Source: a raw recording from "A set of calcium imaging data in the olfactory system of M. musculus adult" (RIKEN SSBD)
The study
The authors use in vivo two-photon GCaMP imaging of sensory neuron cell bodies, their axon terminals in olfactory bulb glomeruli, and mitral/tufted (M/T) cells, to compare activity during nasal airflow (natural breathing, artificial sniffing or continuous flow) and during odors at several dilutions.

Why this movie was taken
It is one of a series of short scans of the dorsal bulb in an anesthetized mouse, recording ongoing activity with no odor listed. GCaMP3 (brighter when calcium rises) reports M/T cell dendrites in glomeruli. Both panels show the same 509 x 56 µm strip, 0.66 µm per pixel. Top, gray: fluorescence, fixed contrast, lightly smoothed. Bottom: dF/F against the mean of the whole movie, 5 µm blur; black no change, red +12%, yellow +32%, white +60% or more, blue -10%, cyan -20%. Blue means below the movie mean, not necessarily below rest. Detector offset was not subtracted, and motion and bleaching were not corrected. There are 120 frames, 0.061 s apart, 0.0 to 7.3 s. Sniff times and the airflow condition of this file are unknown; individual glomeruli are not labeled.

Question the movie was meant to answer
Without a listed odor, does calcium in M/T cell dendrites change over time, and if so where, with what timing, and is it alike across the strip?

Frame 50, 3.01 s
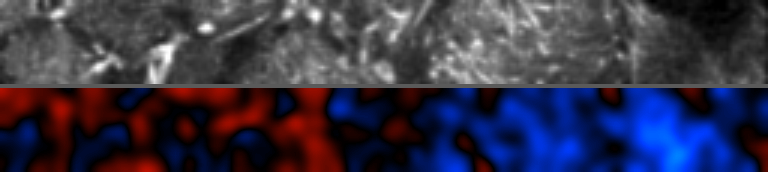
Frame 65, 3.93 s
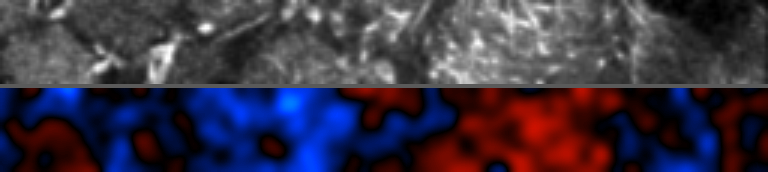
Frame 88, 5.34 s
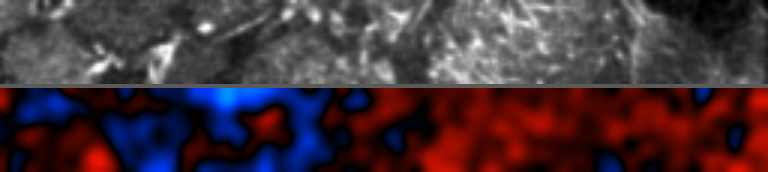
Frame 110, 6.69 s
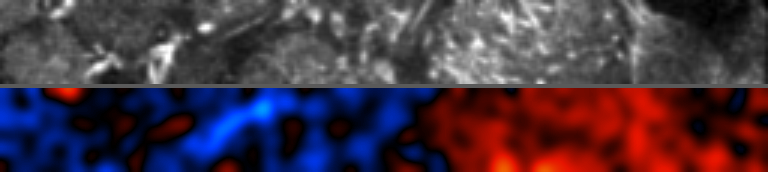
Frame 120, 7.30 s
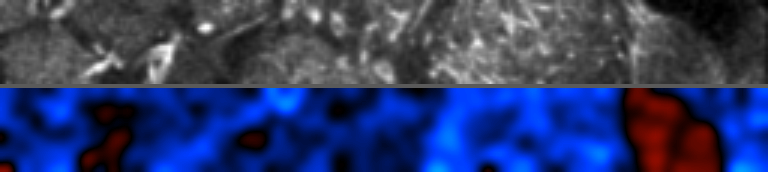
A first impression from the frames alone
One glomerulus is switched on and off for several breathing-like cycles while its neighbours keep cycling. The third glomerulus fires strongly at about 0.1-0.25 s and 2.57-2.70 s, more weakly at 4.78 s, and again at 6.13-6.44 s and 7.11 s. Between these episodes it stays low for roughly a second (3.1-4.3 s and 5.2-6.0 s in the kymograph). The smooth and meshed glomeruli keep their ~0.35 s rhythm throughout, so the fast drive persists somewhere in the tissue. When the third glomerulus does respond, it is late in the cycle. Inference: a threshold-like gate, such as external tufted cell bursting, slow inhibition or fluctuating receptor drive, passes only some cycles.

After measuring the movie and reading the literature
Neighboring smell-bulb glomeruli follow one rhythm unevenly
In an anesthetized mouse with no odor listed, two olfactory-bulb glomeruli brighten on nearly every beat of a shared breathing-like rhythm while a third brightens irregularly, and this movie cannot tell whether the third skips beats or simply adds its own slow activity to a weak rhythm.

What the gate claim needs first: a test against slow activity simply added to a steady weak rhythm. I ran it, and in this movie it came out against the claim. Surrogates with no gate match the third glomerulus's cycle-to-cycle variability (sd 5.7 vs 5.3, p 0.34) and mostly its onset clustering (p 0.049 to 0.63 over five thresholds). Respiration, receptor axons and drugs cannot be tested.

What is seen is still clear. Two glomeruli, meshed and smooth right, brighten on 21 of 21 and 19 of 20 cycles of a 2.85 Hz rhythm. That rate suits breathing or imposed airflow, but no trace is supplied. The third exceeds the same criterion on 8 of 21 cycles. It peaks at 0.12, 2.70, 4.78, 6.19, 6.44 and 7.11 s and is low at about 3.1-4.4 and 5.2-6.0 s. Most of its variance (71%) is slower than 1.3 Hz. The signal fills the rounded profile, both halves agree (r 0.89-0.91), and shifts are tiny and unrelated. Its locked part trails the meshed glomerulus by about 90 ms. Slow decline deepens the later lows, and all lows are relative to the movie mean.

Three parts of the reader's claim shrink. 'On and off' is not shown: amplitudes are graded and some rhythm remains in the lows, perhaps half of it leak. 'Neighbours keep cycling' is true of 2 of the 4 other glomeruli measured. The gate is one of two live readings: I give ungated slow activity about 50% and intermittent recruitment about 40%. Breath depth alone is unlikely, since the regular glomeruli vary little and do not covary with the third.

Elsewhere, irregular glomeruli lie beside regular ones in files 05 and 18; file 13 is too saturated. Only one of four irregular glomeruli tested, the middle one of file 05, clearly varies more than the ungated model allows (p < 0.001); its onset test still depends on threshold (p 0.003 to 0.37). The other two gave mixed results. Tests were not corrected for multiplicity.

Processing is unlikely to have made the pattern: gamma was inverted and smoothing is spatial. Possible frame averaging or thinning from the roughly 28 Hz scan named in the record could not be checked.

The nearest paper I opened, PMC7378796, shows cell-specific sniff-locking without odor, in averages. What remains new is single-cycle irregularity of a whole glomerulus beside a regular one. The likely source paper was not readable and may show it. I score this a new case of a known kind, with the gate untested in cause and unproven in this movie.

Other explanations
1. Intermittent, phase-timed recruitment, the reader's gate (about 40% for this glomerulus). For: in the kernel fit 35-40% of cycles are near zero against 0% in meshed (but the fit assumes one event per cycle); cycle size unrelated to meshed (rho 0.06, p 0.81) or smooth right (rho 0.00); file 05 middle glomerulus, 8 of 21 cycles, beats the ungated model in cycle variability. Against: not required here (p 0.34); graded; broad phase preference in the kernel fit. External tufted bursting, slow inhibition and receptor input cannot be separated.
2. Breath depth alone (about 5%). Against: the regular glomeruli vary little (CV about 0.22) and do not covary with the third. A private near-threshold input could still amplify small differences.
3. Focus, motion or bleaching (about 5%): argued against by small shifts and the sharp border; drift does contribute to the later lows.
4. Optical leak explains perhaps half of the residual in the lows, not the events.
5. Events shared with the lower-left glomerulus: band-passed r 0.30, circular-shift p 0.019, but cycle rho 0.31, p 0.17; suggestive only.
Receptor axons as the origin of either kind of irregularity remain open; rat M/T firing survived olfactory-nerve lidocaine, though the block was incomplete.

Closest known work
Nearest, PMC7378796 (opened by passages): two-photon sniff-locking without odor in receptor terminals and M/T somata; 67.5% of tufted and 17.8% of mitral cells lock, with cell-specific phase. Same: only part of the population locks, with varied phase. Left as new: single-cycle irregularity of a whole glomerulus beside regular ones; the passages I read give inhalation-triggered averages.
PMC6597857 (opened): clean-air responses in under 10% of superficial tufted cells and no mitral cells; baseline fluctuates over a trial. Differs: averages, 0.25 Hz.
PMC3610170 (opened): says each sniff gives a small response in all glomeruli without odor; the weak locking of some glomeruli here differs.
PMC4254087 (opened): rat mitral bursts over 100 s, respiration-entrained, asynchronous between adjacent cells. Same: rhythm expressed in some periods; far slower, single cells.
PMC3432043 (opened): masked respiratory oscillations revealed by excitability.
PMC3166066 (opened): ongoing firing survives olfactory-nerve lidocaine.
PMC5179112 (opened): respiration gates sensory responses; variable coupling in some cells.

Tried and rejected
Two-state (all-or-none) amplitudes: one Gaussian preferred in the main third, main lower-left, file 05 middle and file 18 B; about 21 cycles each, so weak. Rejection of the ungated model: failed in the main third. Onset clustering as proof of gating: dropped, as ungated surrogates also cluster and the result depends on threshold. Earlier looser list of 14 onsets: R 0.59. Link to regular neighbours' cycle size: none in main; file 05 rho -0.40, p 0.07. Alternate cycles as a rule: only file 05. Raw lag-1 of -0.86 in file 05: replaced by a kernel fit with shuffles, since decay alone makes it negative. Silence in the lows: not established. No correction was made for testing several glomeruli and thresholds; ROIs were chosen after seeing the maps. Not runnable: respiration, receptor axons, drugs, longer recording.

